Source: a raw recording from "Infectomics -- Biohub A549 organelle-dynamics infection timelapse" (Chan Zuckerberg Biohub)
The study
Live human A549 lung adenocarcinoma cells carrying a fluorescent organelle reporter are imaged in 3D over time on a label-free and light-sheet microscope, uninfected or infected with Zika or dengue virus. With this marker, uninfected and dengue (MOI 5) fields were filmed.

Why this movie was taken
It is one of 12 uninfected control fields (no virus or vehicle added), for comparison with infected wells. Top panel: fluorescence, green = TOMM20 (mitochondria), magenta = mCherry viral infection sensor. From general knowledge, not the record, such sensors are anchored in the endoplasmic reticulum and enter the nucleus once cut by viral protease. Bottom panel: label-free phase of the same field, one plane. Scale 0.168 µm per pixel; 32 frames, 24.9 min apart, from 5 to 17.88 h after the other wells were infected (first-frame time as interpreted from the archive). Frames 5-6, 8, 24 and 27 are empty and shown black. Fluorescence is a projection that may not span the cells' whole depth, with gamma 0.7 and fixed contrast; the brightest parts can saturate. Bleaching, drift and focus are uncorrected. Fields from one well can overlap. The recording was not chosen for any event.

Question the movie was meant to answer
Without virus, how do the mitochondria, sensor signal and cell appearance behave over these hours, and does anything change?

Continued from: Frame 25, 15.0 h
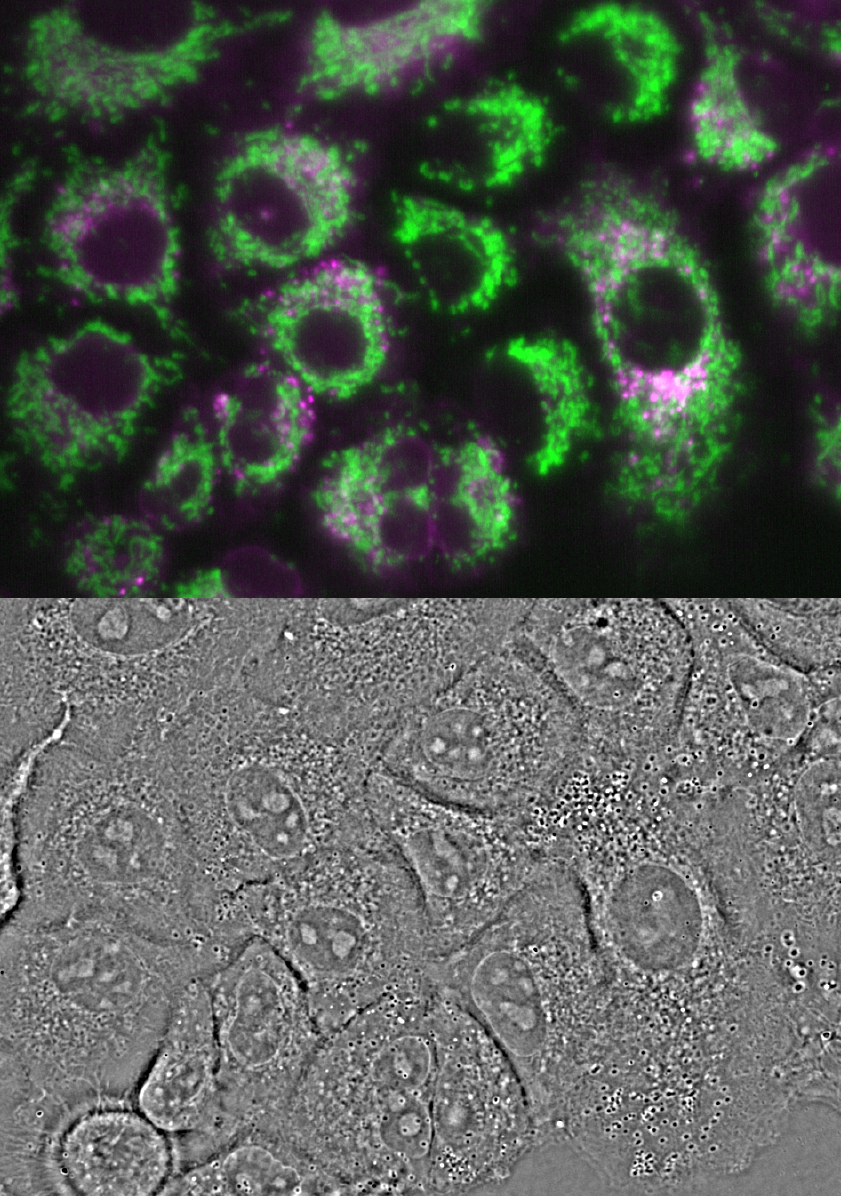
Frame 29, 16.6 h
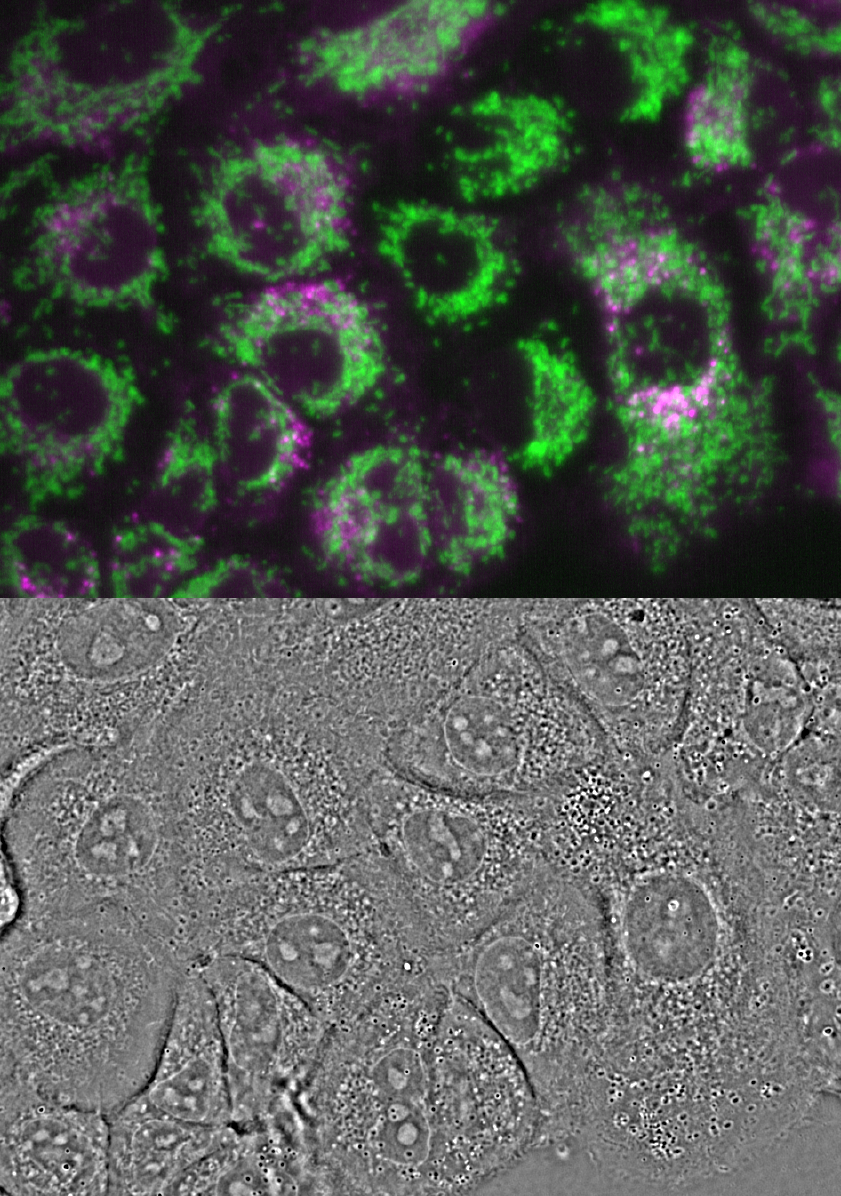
The lower-left cell completes mitosis: by 15.4 h it has become two compact daughters, and by 16.2–16.6 h both are spreading with nucleoli and perinuclear mitochondria. Cleavage is again fast and re-spreading slower. Both daughters inherit sensor puncta. The outer one shows a bright cluster at 16.2 h, about 1.7 times its sister's sensor, but at 15.4 and 16.6 h the two differ by only about a fifth. Both cells run off the edge of the field, so this division cannot show whether the puncta were shared unequally or followed their position in the mother.

The upper sensor-poor daughter extends its open crescent into a nearly complete ring, while its sister keeps a one-sided cap. Mitochondrial pieces reappear over several nuclei at once, supporting a shift in imaged depth.

The lower-central cell's two nuclear profiles now look joined by a narrow waist, with a third nucleolus at the waist, which further supports a single lobed nucleus. No nucleus gains strong sensor, including in the new daughters.

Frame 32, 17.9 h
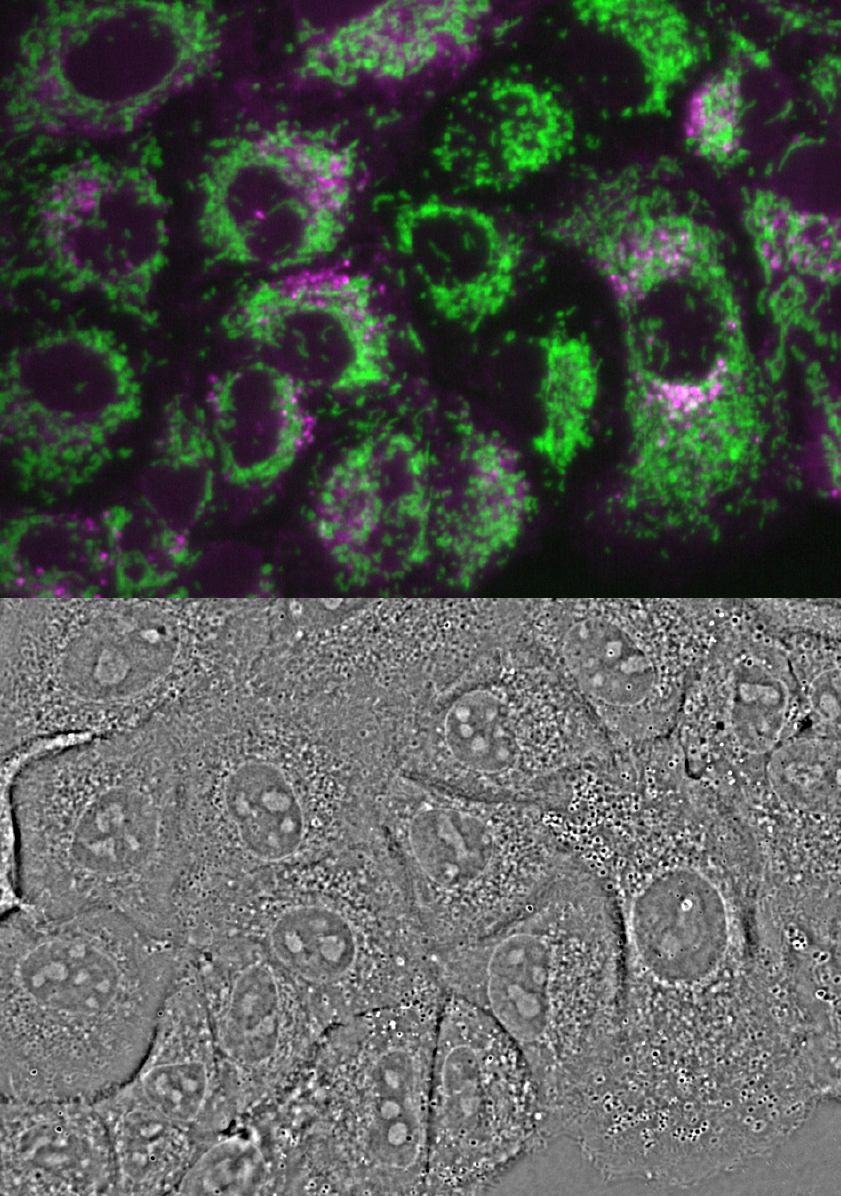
The field ends in interphase: no cell rounds up, and the newest lower-left sisters flatten further while their sensor puncta stay outside the nuclei and look about evenly shared. The upper sensor-poor daughter reopens its nearly complete mitochondrial ring into a crescent by 17.0 h, and its sister keeps a one-sided cap, so these arrangements remain reversible. Threads look sharper at 17.9 h than at 17.5 h in most cells at once, which is refocusing rather than synchronized fusion.

The large cell keeps its upper vesicle cluster and its loosened far one, while its main sensor cluster stays beside the nucleus, again fitting separate compartments. The lower-central cell shows nucleoli lined up within what looks like one elongated nuclear outline, as expected of a lobed nucleus.

Over these 13 hours, uninfected cells completed five visible divisions, with transient, partial mitochondrial shortening in mitosis and lasting differences between cells. No nucleus gained strong sensor and no cell visibly died, although one at the left edge retracted out of view; faint, fluctuating nuclear signal is therefore baseline.

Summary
These uninfected A549 cells keep cycling while each interphase cell holds a characteristic mitochondrial layout. Five divisions complete: by 5.4 h, between 5.8 and 7.5 h, by 10.0 h, by 10.8 h and by 15.4 h. Mothers round up on retraction fibres and their mitochondria shorten and spread, as CDK1-driven Drp1 fission does elsewhere (PMC7998912), but only two fragment clearly; three keep threads several micrometres long. Where sampling allows, cleavage fits within one 25-minute interval, while daughters take longer to spread, re-form visible nucleoli and gather mitochondria around the nucleus. The central cell's daughters carry crescents or caps of mitochondria from 7.5 h to the end; the upper one nearly closes into a ring and reopens. The large right-hand cell never divides, but remodels its network and disperses its far vesicle cluster. Sensor is brightest in extranuclear puncta, probably partly lysosomal, over a faint haze with nuclear rims; the puncta move within cells and often pass unequally to daughters. No cell visibly dies.

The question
The movie answers it well for these cells. Without virus, mitochondria change transiently at mitosis (5.0, 6.2, 9.6, 10.4 and 15.0 h) and fluctuate in interphase; no field-wide collapse appears, and peripheral thread lengths at 17.9 h match those at 5.0 h. No nucleus gains strong sensor, even after division (7.5, 12.1 and 17.9 h), whereas in a dengue-infected field of this experiment many nuclei are already several-fold brighter at the first frame. Faint nuclear signal is therefore baseline, with its source unresolved. Total sensor falls by about a fifth and puncta dim further; puncta also dim in two other fields of this well, so bleaching is likely. Cells remain attached with intact nuclei, though one left-edge cell retracts out of view. Five black frames, projection depth and one field limit rates.

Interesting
1. Several cells, including the central lineage and two cells above it, combine bright TOMM20 with weak sensor. Discrete puncta above the level of the sensor-less control well show that at least the central lineage is a low expresser, not sensor-free. Many cells in that sensor-less well share their one-sided mitochondrial caps, so the layout may go with low sensor. Such cells might under-report infection. The difference is clear, its cause a guess. Test by sorting them, measuring sensor DNA and mRNA, and infecting them with viral-antigen staining.

2. Sisters inherit unequal sensor after the divisions near 5.4, 10.0 and 10.8 h, about 1.5-, 1.9- and 3- to 4-fold. In the first two, TOMM20 is shared about equally, so puncta were partitioned separately, and position at cleavage fits the second. In the third, TOMM20 is just as skewed and one daughter is about twice as large, so unequal cleavage is the simpler cause. Confidence is moderate, because projection may miss organelles. Test with LysoTracker or LAMP1 and a spindle marker, imaging full volumes every minute.

3. The large cell's far vesicle cluster is tight from 5.8 to 12.9 h but mostly dispersed from 13.3 h, while its juxtanuclear sensor cluster stays put. These are probably separate compartments, perhaps lipid droplets and lysosomes; dispersal could reflect microtubule transport. Confidence is moderate for separation, low for identity. Test with BODIPY, LAMP1 and nocodazole.

